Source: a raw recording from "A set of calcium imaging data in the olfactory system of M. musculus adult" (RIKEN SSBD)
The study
In vivo two-photon GCaMP imaging at several stages of the adult mouse olfactory system, comparing activity during nasal airflow (natural breathing, artificial sniffs or continuous flow) and during odors at several dilutions.

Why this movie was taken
It is one trial of a series with octylamine 1:100 under continuous or periodic airflow; this one is labelled continuous. It films the olfactory bulb of a living mouse, with GCaMP (variant not recorded) in mitral/tufted cells, probably their dendrites in glomeruli (inferred). Odor, dilution and airflow are inferred from file labels; the odor itself may be pulsed. Both panels show the same 509 x 24 µm strip, 0.66 µm per pixel. Top, gray: fluorescence. Bottom: dF/F against the mean of 47-52 s, blurred by 4 µm: black no change, red +30%, yellow +80%, white +150% or more, blue -25%, cyan -50%. 207 frames, 0.106 s apart, each the mean of 3 scans, cover 47.0-68.8 s of a 76 s recording. Odor onset is not recorded; about 54 s is inferred from sampled trials of the series. No motion or bleaching correction; detector offset not subtracted. Not chosen for its content; it may be uneventful.

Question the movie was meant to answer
Does fluorescence change along the strip around the odor period under continuous airflow, and if so where, when and in which direction?

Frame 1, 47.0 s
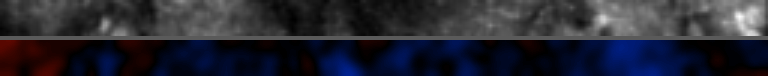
Mitral and tufted cells, the output neurons of the olfactory bulb, report their calcium here through GCaMP. Each sends a primary dendrite into a glomerulus, where its tuft receives glutamate from the axons of olfactory sensory neurons that share one receptor type. Spikes and synaptic input open calcium channels and raise GCaMP fluorescence, while periglomerular and granule interneurons can hold the cells down. An odor should therefore excite some glomeruli and leave others unchanged or suppressed. Airflow alone can also drive the sensory neurons, which are mechanosensitive as well as odor-sensitive, and steady flow removes much of the sniff-locked rhythm that normally packages their input. The trial asks what octylamine, an amine, adds on top of that.

The network now appears to be at its ongoing pre-odor level, about 7 s before the inferred onset. Hazy GCaMP-bright patches separated by dimmer gaps probably are dendritic neuropil of different glomeruli, with vessels or cell-body-rich borders between them, and the brightest small spots may be thick dendrites or somata. Calcium sits slightly above the baseline mean at one end of the strip and slightly below it in several other patches. Such weak, mixed deviations fit spontaneous activity, but noise or slight brain movement could produce them too.

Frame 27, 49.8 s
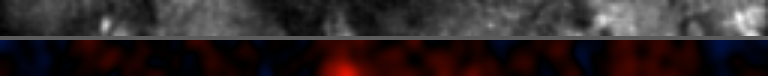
One small group of mitral/tufted dendrites is firing in brief bursts before the inferred odor onset. In the dim gap between two glomerulus-like patches, fine processes across about 25-30 µm brighten to roughly +60% at 48.0 s, fall below baseline by 48.4 s, and rise again, more weakly, at 49.8 s. The processes brighten in place while neighbouring structures hold still, which favours a calcium transient over brain movement. Probably it is spontaneous bursting, which external tufted cells show in slices, or a response to airflow; two sampled peaks cannot establish a rhythm, and bursts between samples could be missed.

The drop between peaks need not be inhibition: the baseline mean includes the bursts, so quiet dendrites read negative. That probably also explains this site's dip at 47.0 s. Elsewhere the network only flickers weakly with changing sign, so this input or excitability is local, and later activity here must be judged against these pre-odor bursts.

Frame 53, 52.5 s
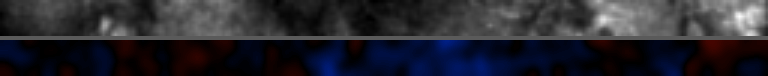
The mitral/tufted network is still in its pre-odor state, and the bursting dendrites have gone quiet. Their calcium falls to about baseline by 50.2 s, returns only weakly at 50.7-51.1 s, and is below the baseline mean at 51.6 and 52.5 s. Since that mean includes their bursts, the low values probably show silence rather than inhibition.

The neighbouring glomerulus-like neuropil tends to swing with them, slightly up at 50.7-51.1 s and down at 50.2, 51.6 and 52.5 s. At 51.1 s much of the strip is weakly raised, and a bright patch farther along dips at 52.1 s and largely recovers by 52.5 s. Shared sensory input or network drive could couple these regions, but small brain movements with breathing or heartbeat could too, so I would soften my earlier claim that the activity is purely local. No patch holds a lasting change, so these swings set the background an odor response must exceed.

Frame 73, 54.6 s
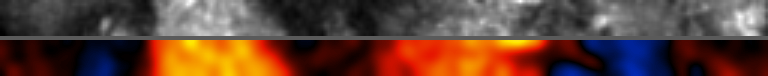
Two glomeruli have been strongly excited, almost certainly by the odor arriving. Until 54.4 s their mitral/tufted dendrites only flicker around baseline; by 54.6 s calcium is up roughly 55-70% across one patch about 75 µm wide, and about 25-55%, less evenly, across a second about 85-100 µm wide. The first leads slightly: at 54.5 s it is already near +30% while the second is near +10%, a gap of about 0.1 s that is too short to say which drives which. Each patch brightens as a whole inside borders that stay put, which argues against movement and fits synchronous glutamate release from sensory axons onto shared tufts, probably amplified by external tufted cells. A mechanical pulse from odor-valve switching could also contribute.

The response is selective. The bursting dendrites between the two patches peak locally near +30% at 54.3 s and are back near baseline at 54.5-54.6 s, resembling their pre-odor bursts. The next glomerulus-like patch is below baseline, but it was also low at 53.6 s, so lateral inhibition is not yet shown.

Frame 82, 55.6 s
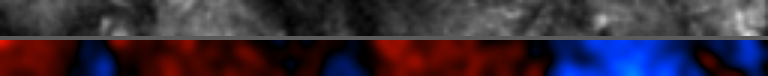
The two excited glomeruli respond with different timing, so each tuft's own circuit, or its own receptor input, shapes the response. The first fires in two bursts: its mitral/tufted calcium peaks near +75% at 54.7 s, is at baseline by 55.0 s, returns to about +65% by 55.4 s and is nearly gone at 55.6 s. The second keeps rising to about +100%, with spots near +150%, at 54.8-54.9 s, then decays to roughly +10% without a visible second peak. External tufted bursting curtailed by periglomerular inhibition could produce the repeat, as could pulsed input; two bursts do not establish a rhythm. The mismatch makes one shared valve pulse a poor full explanation; in other work with artificial inhalation, mitral/tufted responses vary in latency and duration more than their sensory input does (PMC6597857).

The next patch stays low and deepens to about -20 to -30% across its width by 55.5-55.6 s, while its structures hold still. Suppression is now more convincing, probably lateral inhibition or reduced sensory drive, though its earlier dip leaves the cause open. Neuropil at the opposite end rises weakly, near +20%, at 55.4-55.5 s. The formerly bursting dendrites fall to their silent level.

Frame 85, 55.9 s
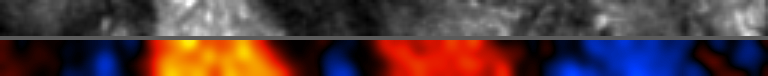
The first glomerulus fires a third burst, so its mitral/tufted tuft is now being driven in regular pulses during the odor. Its calcium is near baseline at 55.7 s, about +25% at 55.8 s and +60% by 55.9 s, across the whole patch and within the same borders. Upstrokes near 54.6, 55.3 and 55.9 s lie about 0.6 s apart. A repeat trial with the same labels pulses at these moments to within 0.1 s, and neither trial shows the rhythm before the odor, whereas trials under periodic airflow do, at one artificial sniff per 0.6 s. An external clock, most likely odor delivered in pulses into steady airflow, therefore probably paces the sensory axons. Free breathing should not align between trials, and an intrinsic rhythm reset by odor onset is less likely. External tufted cells may still sharpen each burst.

The second glomerulus rises with it this time, from about +5% to +30%, but one shared upstroke does not show a shared drive.

The suppressed patch eases from about -23% at 55.6 s to -15% at 55.8 s and is at -18% by 55.9 s. Its loss of activity thus has a sustained part and perhaps a cyclic one. Neuropil at the opposite end returns to about baseline, and the formerly bursting dendrites remain silent.

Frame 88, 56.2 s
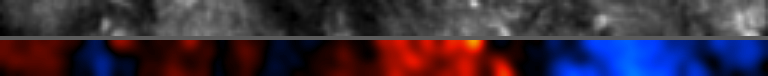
The first glomerulus ends its third burst as a unit. Its mitral/tufted calcium holds near +55% at 56.0 s, halves to about +25% at 56.1 s and is almost at baseline by 56.2 s, within unchanged borders. So synchronous a fall means firing stopped across the tuft, most simply because each pulse of sensory input ends, with periglomerular inhibition probably helping to cut it off.

The second glomerulus stays near +30% through 56.1 s and has sagged only to about +20% by 56.2 s. Since GCaMP can fall quickly next door, sensor lag alone is a poor explanation; longer input or weaker local inhibition probably sustains its firing. The shared upstroke thus leads to different offsets.

The suppressed patch deepens from about -18% to -26% as the burst falls away, reaching -30% in places, and the neuropil beyond it also dips. The formerly bursting dendrites edge above baseline at 56.2 s, too weakly to call a burst, while the opposite end rises about 15-20% at 56.0-56.1 s, just behind the burst peak.

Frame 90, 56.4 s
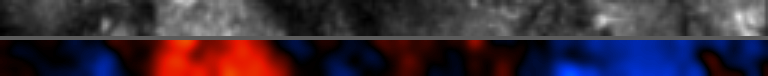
The first glomerulus fires a fourth burst, which strengthens the case for paced firing during the odor. Its mitral/tufted calcium is only about +5% at 56.3 s but reaches roughly +30% across the patch by 56.4 s, and may still be rising. This upstroke comes about 0.6 s after the last, keeping the earlier spacing, as expected if pulsed sensory input sets the rate.

The second glomerulus does not join. Its calcium drops from about +20% at 56.2 s to +10% at 56.3 s and +5% at 56.4 s, so its firing outlasted the third burst only briefly. The decline begins before the neighbour visibly brightens, so that burst probably did not trigger it; local inhibition or waning input fits better. One shared drive for both tufts now looks intermittent at most.

The suppressed patch eases to about -15% but stays low as the burst starts. The opposite end returns to baseline and the formerly bursting dendrites stay quiet.

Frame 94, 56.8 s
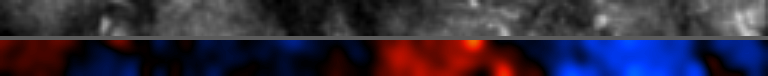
The first glomerulus completes its fourth burst, and two neighbouring regions now look like parts of the same rhythm at different phases. Its mitral/tufted calcium peaks near +50% across the patch at 56.5 s, falls to about +10% by 56.7 s and is at baseline by 56.8 s. The four peaks so far run near +75, +64, +59 and +49%, a steady decline that fits adaptation of the sensory neurons or growing local inhibition.

Neuropil at the opposite end rises to about +28% at 56.6 s, 0.1 s behind it. Its earlier rises near 55.4 and 56.1 s also trailed a burst, so they were cycles rather than flicker, probably the same pulsed input arriving with a longer latency.

The suppressed patch deepens again to about -25%, with parts near -30%, as the burst wanes. That repeats its earlier pattern, suggesting a rhythmic component on top of sustained inhibition or lost input.

The second glomerulus is the exception. It climbs to about +15-20% by 56.8 s while the first is silent, after rising with the third burst and skipping the fourth, so it holds no fixed phase. The formerly bursting dendrites stay quiet.

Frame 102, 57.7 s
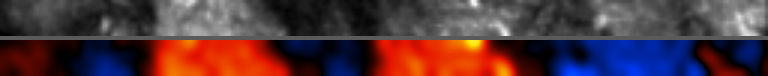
The first glomerulus keeps its rhythm through two more bursts, while its excited neighbour fires without a fixed relation to them. Mitral/tufted calcium in the first reaches about +40% by 57.2 s, is nearly at baseline by 57.4 s and returns to about +38% at 57.7 s. Spacing stays near 0.6 s, but each burst is now only about half the first, so the response has adapted, probably in the sensory neurons or through growing inhibition.

The second peaks weakly near +24% at 56.9 s while the first is silent, sags through the fifth burst, then starts rising by 57.6 s and reaches about +37% with the sixth. Its peaks have come roughly 0.1, 0.4 and 0 s after the neighbour's. The external pacing therefore controls the second tuft poorly, and its own excitability, perhaps external tufted bursting limited by local inhibition, probably sets when it fires.

The opposite end follows the fifth burst again, near +25% at 57.3 s and at or below baseline by 57.6 s. The suppressed patch is deepest then too, about -25%, and eases to about -14% by 57.6 s. That supports burst-linked inhibition atop a sustained loss, though rhythmic input could do likewise. The formerly bursting dendrites stay quiet.

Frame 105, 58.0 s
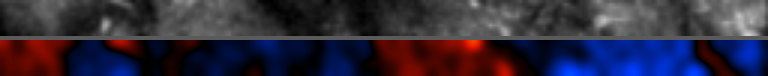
Both excited glomeruli happen to end the sixth burst together, though the second switches off less completely. Mitral/tufted calcium in the first falls from about +38% at 57.7 s to +13% at 57.9 s and to baseline, or slightly below, by 58.0 s. The second falls over the same frames but keeps about +12%, with about +40% in a small spot that is probably a thick dendrite or soma. Its tuft probably receives longer input or weaker local inhibition, and one matched ending does not show coupling when the earlier bursts were out of step.

Neuropil at the opposite end again follows late, near +25% at 57.8-57.9 s and waning by 58.0 s. The suppressed patch deepens with it, to about -27% at 57.9 s, then eases to about -16%. This repeated dip, 0.1-0.2 s behind the burst peak, fits interneuron-mediated inhibition on top of a sustained loss, but rhythmic input in opposite phase could look the same. Suppression tied to each inhalation is known in a minority of mitral/tufted cells (PMC6597857). The formerly bursting dendrites stay quiet.

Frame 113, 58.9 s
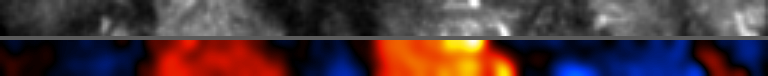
The first glomerulus keeps its 0.6 s rhythm, while the second fires its strongest burst since the initial response, starting out of phase. Mitral/tufted calcium in the first reaches about +37% by 58.3 s, is at baseline by 58.7 s and returns to about +23% by 58.9 s. The second lies silent through that peak, climbs slowly from 58.4 s, then reaches about +40% at 58.7 s and +50% as the first fires again. Its small bright spots exceed +100%, so thick dendrites or somata probably spike strongly there. The pulses that pace the first tuft evidently do not time the second; recovery from inhibition or adaptation during its skipped cycle could explain the larger burst.

Neuropil at the opposite end again lags, peaking near +28% at 58.4 s. The suppressed patch deepens with it to about -25%, yet eases to -5 to -10% during the second glomerulus's burst. That argues against this neighbour as the inhibition's main source. The formerly bursting dendrites stay quiet.

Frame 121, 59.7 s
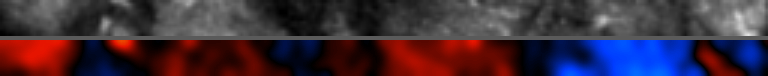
The first glomerulus keeps bursting while the second's large burst winds down slowly, so the tufts still share little timing. Mitral/tufted calcium in the first peaks near +33% at 59.0 s, is at baseline by 59.2 s, peaks again near +38% at 59.5 s and drops from about +34% to +9% in one frame at 59.7 s. That suggests abrupt, tuft-wide silencing as the input pulse ends, though axial brain movement could contribute. Peak size has hardly changed over the last few bursts, so the early adaptation has levelled off. The second peaks near +50% at 59.1 s, declines to about +13% by 59.4 s, then stays near +15-20%, probably on longer input or weaker local inhibition.

Neuropil at the opposite end rises just behind both bursts, near +25%, and outlasts them by about 0.1 s. The suppressed patch deepens with it to about -22% at 59.2 s and -26% at 59.7 s, easing to about -8% between. So the dips track the first glomerulus's cycle, through interneurons or an opposite-phase input.

The formerly bursting dendrites rise from their silent level to about +10%, locally near +25%, at 59.6 s, a weak burst like those before the odor.

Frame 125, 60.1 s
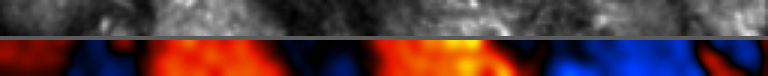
The two excited glomeruli now start a burst at the same moment, as they have not done since the third burst. The first is silent, slightly below baseline, at 59.8-59.9 s, then its mitral/tufted calcium rises to about +13% at 60.0 s and +37% at 60.1 s, keeping its 0.6 s rhythm. The second, which had decayed to about +5%, rises over the same frames to +45%, with spots near +85%. Since the second has ignored most pulses, this match may be chance, or its preceding quiet cycle may have let inhibition wear off so that the pulse could trigger it.

Neuropil at the opposite end falls to baseline by 59.9 s and starts rising only at 60.1 s, a frame later.

The suppressed patch eases from about -26% to -7% when the others are quietest, then returns to about -18% as they fire. Between dips it sat near -15% early in the odor, so the sustained part of its suppression is shrinking and most of it is now cyclic, through interneurons or opposite-phase input. Its flank next to the second glomerulus behaves differently, holding near -12% with little cycling. The formerly bursting dendrites are silent again.

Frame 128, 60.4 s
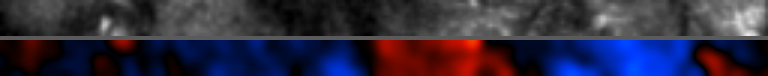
The two excited glomeruli started this burst together but end it at different times, the first switching off sooner and more completely. Its mitral/tufted calcium falls across the whole tuft from about +37% at 60.1 s to +24%, then +5%, and is slightly below baseline by 60.4 s. The second holds near +45% through 60.2 s before dropping to about +15% by 60.4 s. Once it starts, that fall is about as fast, so the second tuft probably fires about 0.1 s longer, through longer input or later inhibition, rather than having slower calcium clearance. The first's undershoot probably shows silencing below its pre-odor activity, though a slight focal shift could add to it.

Neuropil at the opposite end again trails, peaking near +24% at 60.2 s and back near baseline by 60.4 s. The suppressed patch dips as usual, from about -7% before the burst to -23% at 60.2 s, and is still near -21% at 60.4 s. The formerly bursting dendrites stay silent.

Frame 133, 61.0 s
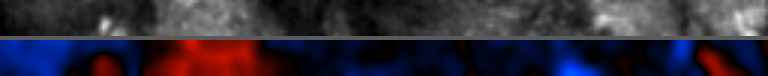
The paced rhythm has stopped, and the first glomerulus is rising again in a different way. No burst appears at the expected time near 60.7 s: its mitral/tufted calcium stays slightly below baseline until 60.6 s, then climbs slowly to about +13% at 60.9 s and +18% at 61.0 s, where earlier bursts rose as far in a single frame. A repeat trial with the same labels also pulses ten times, stops at this moment and then climbs. The train of input pulses has therefore probably ended, and the slow rise looks like an after-response: release from inhibition, lingering odor or the steady airflow regaining effect.

The second glomerulus does not join, falling from about +15% to baseline by 60.9 s.

The suppressed patch recovers steadily from about -21% to near baseline and shows no new dip, as expected if the pulses have ended, although its flank toward the second glomerulus stays near -13%. Neuropil at the opposite end loses its cycle as well and sinks to about -14%, below its pre-odor level, perhaps inhibition or adaptation left behind by the odor. The formerly bursting dendrites return almost to baseline without a burst.

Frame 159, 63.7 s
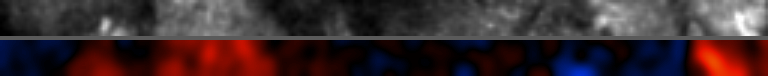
The paced cycle has given way to a sustained state after the odor pulses. The first glomerulus's mitral/tufted calcium reaches about +28% at 61.4-61.7 s, then stays near +13-22% through 63.7 s with none of the earlier deep troughs. The repeat trial under continuous airflow shows the same plateau, while it is weak or absent in two trials under periodic airflow. Lingering odor, steady airflow drive or release from inhibition could sustain it; a slow focal shift could contribute.

The second glomerulus is mostly quiet but fires a small burst, near +13%, at 62.6 s. The suppressed patch flickers just below baseline with no renewed deep dip, so its inhibition or input loss has largely lifted, except in its flank, which stays about 10% low. The opposite end recovers almost to baseline.

The formerly bursting dendrites fire again, from 62.7 s and up to about +55% locally at 63.3 s, then quiet by 63.7 s. Their return fits a mild restraint during the odor, though sparse spontaneous firing could also leave such a gap.

Beyond the suppressed patch, a streak brightens slowly, from about +7% to +26%. The tissue shifts sideways by less than 0.2 µm, and the repeat trial brightens at the same place and time, so random displacement is unlikely. A slow calcium rise, a blood-vessel response or a repeatable focal change after the odor could explain it.

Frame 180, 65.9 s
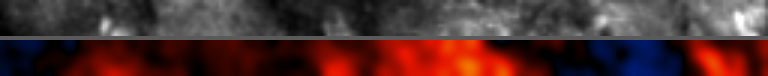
The second glomerulus becomes active again after the odor pulses, firing repeated bursts at irregular intervals. Its mitral/tufted calcium peaks near +34% at 64.2-64.4 s, falls to +10% at 64.8 s, then peaks near +30% at 65.1 s and +38% at 65.5 s, drops to about +19% at 65.8 s and is rising again, near +29%, at 65.9 s. The whole tuft brightens within fixed borders, which favours firing over movement. Before the odor this tuft never exceeded about +8%, so the odor has probably left it more excitable or with lingering input. The uneven spacing fits bursting by its own circuit better than a pulsed drive.

The first glomerulus's plateau fades to about +6%, so its excitation is waning independently.

The suppressed patch dips to about -10% at 64.1, 65.0 and 65.7 s and nears baseline at 64.8 and 65.2 s. These small dips keep no consistent relation to the second glomerulus's bursts, so inhibition from it is not supported.

The formerly bursting dendrites stay mostly silent until 65.7 s, then rise to about +30% locally by 65.9 s, another burst. The streak beyond the suppressed patch stays up, near +25-30%, while both excited glomeruli change, so it is separate from their firing.

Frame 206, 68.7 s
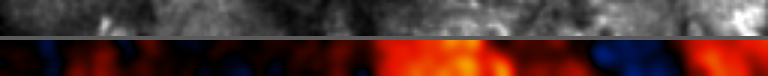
The second glomerulus still fires separate, irregular bursts well after the odor pulses, while most of the strip stays near its pre-odor level. Its mitral/tufted calcium peaks near +44% at 66.0 s, rises weakly to +25% at 66.6 s, then lies near +10% until 67.3 s and stirs to about +16% at 67.5-67.7 s. It reaches about +48% across the tuft at 68.3 s, with spots near +90%, falls to +24% at 68.6 s and is climbing again, near +38%, at 68.7 s. So two bursts follow each other within half a second, rather than one long one. Raised excitability of this tuft or renewed sensory drive could cause this; a single odor-off rebound is less likely for bursts spread over several seconds, though odor offset is not recorded.

The first glomerulus returns to baseline, so its plateau has ended. The formerly bursting dendrites fire weakly at 66.0 and 66.8 s, then stay quiet through both late bursts.

The suppressed patch stays within about 10% of baseline, lowest at 66.4 and 67.3 s and near zero during the 68.3 s burst, which gives no support to inhibition by the second glomerulus. Beyond it, calcium signal in the streak stays near +30%, with parts near +50%, unrelated to the bursts: a slow calcium rise, a vascular change or a repeatable focal change.

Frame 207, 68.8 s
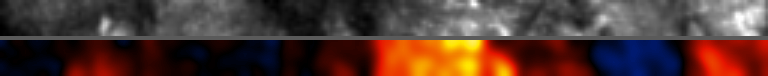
The second glomerulus is in the upstroke of a new burst as the movie ends, only about half a second after the previous one. Its mitral/tufted calcium rises from about +38% to +52% across the tuft, with spots just above +100%, inside the same borders. It had fallen to about +24% two frames earlier, so the high level reflects repeated firing, not one burst prolonged by weak inhibition. The first glomerulus and the formerly bursting dendrites stay near baseline, apart from a slight rise in the latter, so this late excitation remains local.

The suppressed patch is only slightly low, about -8%, within the range of its irregular post-odor flicker, so it shows no clear inhibition from the firing neighbour. Beyond it, neuropil at the strip's end falls from about +26% to +18% in one frame, too brief a change to separate firing from movement.

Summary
Mitral/tufted dendrites receive sensory-axon glutamate in glomeruli, while interneurons can restrain them; GCaMP reports the resulting calcium. Before the odor, most of the strip flickered weakly, and only a small dendrite group between two patches burst (48.0, 49.8 s). From 54.5 s two glomeruli brightened, the first about 0.1 s ahead, almost certainly with odor arrival; the second peaked near +100%, with spots near +150%, at 54.8-54.9 s. The first fired ten pulses 0.60 s apart until 60.1 s, halving from +75% to about +37% and returning to baseline between most of them. The opposite end rose 20-28% about 0.1 s behind each pulse from the second onward, and the patch beyond the second glomerulus dipped to about -25% just after each. The second glomerulus fired at irregular phases. After 60.4 s the pulsing stopped everywhere at once: the suppressed patch recovered, the opposite end sank below baseline, and the first glomerulus rose slowly to a +28% plateau that faded by about 67 s. The second burst irregularly from 64 s to the end. Pulsed odor input probably set the 0.6 s rhythm.

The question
Yes, fluorescence changes along the strip from 54.5 s, close to the inferred onset. It rises across two glomeruli (54.6, 55.9 s), rises weakly at the opposite end (58.4 s), and falls in the patch beyond the second (55.6, 57.9, 60.2 s). Borders stay put and sideways movement is below 0.2 µm, which favours neural activity, although focal shifts remain uncorrected. A repeat trial reproduces the onset, pulses, dips and plateau, so they are tied to the stimulus, but without a blank the odor cannot be separated from valve effects. Before the odor neither continuous trial shows the 0.6 s rhythm, while two periodic trials show it in the first glomerulus and the suppressed patch, so airflow here was indeed steady. The detector offset makes the percentages approximate, probably underestimates.

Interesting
1. The first glomerulus pulses at 1.66 Hz during the odor despite steady airflow. The interval matches the artificial-sniff clock, and the repeat trial pulses within 0.1 s of the same times, so I am fairly confident that the stimulus paces it, probably as odor pulses, rather than breathing or free-running external tufted cells. The valve record, a photoionization trace of the odor and imaging of sensory axons would settle this.

2. The second glomerulus answers the onset strongly but then ignores most pulses, and it bursts irregularly long after them. Late activity also appears in the other trials, so the odor probably leaves this tuft excitable, though lingering odor is possible. Longer recordings with blanks would test this, and local GABA-receptor block would test whether inhibition sets burst timing.

3. The suppressed patch dips 0.1-0.2 s after each burst of the first glomerulus. Yet under periodic airflow, where the first glomerulus fires as strongly or more so, this patch is excited by each odor pulse. Simple lateral inhibition therefore looks insufficient; strong lateral inhibition is also reported to be scarce, from about 5% of glomeruli (PMC6367436). Perhaps steady airflow drives this patch tonically and odor pulses reduce that drive, since about half of glomeruli have airflow-responsive sensory axons (PMC13116878). Silencing the first glomerulus and imaging sensory axons under both airflows would separate these ideas.

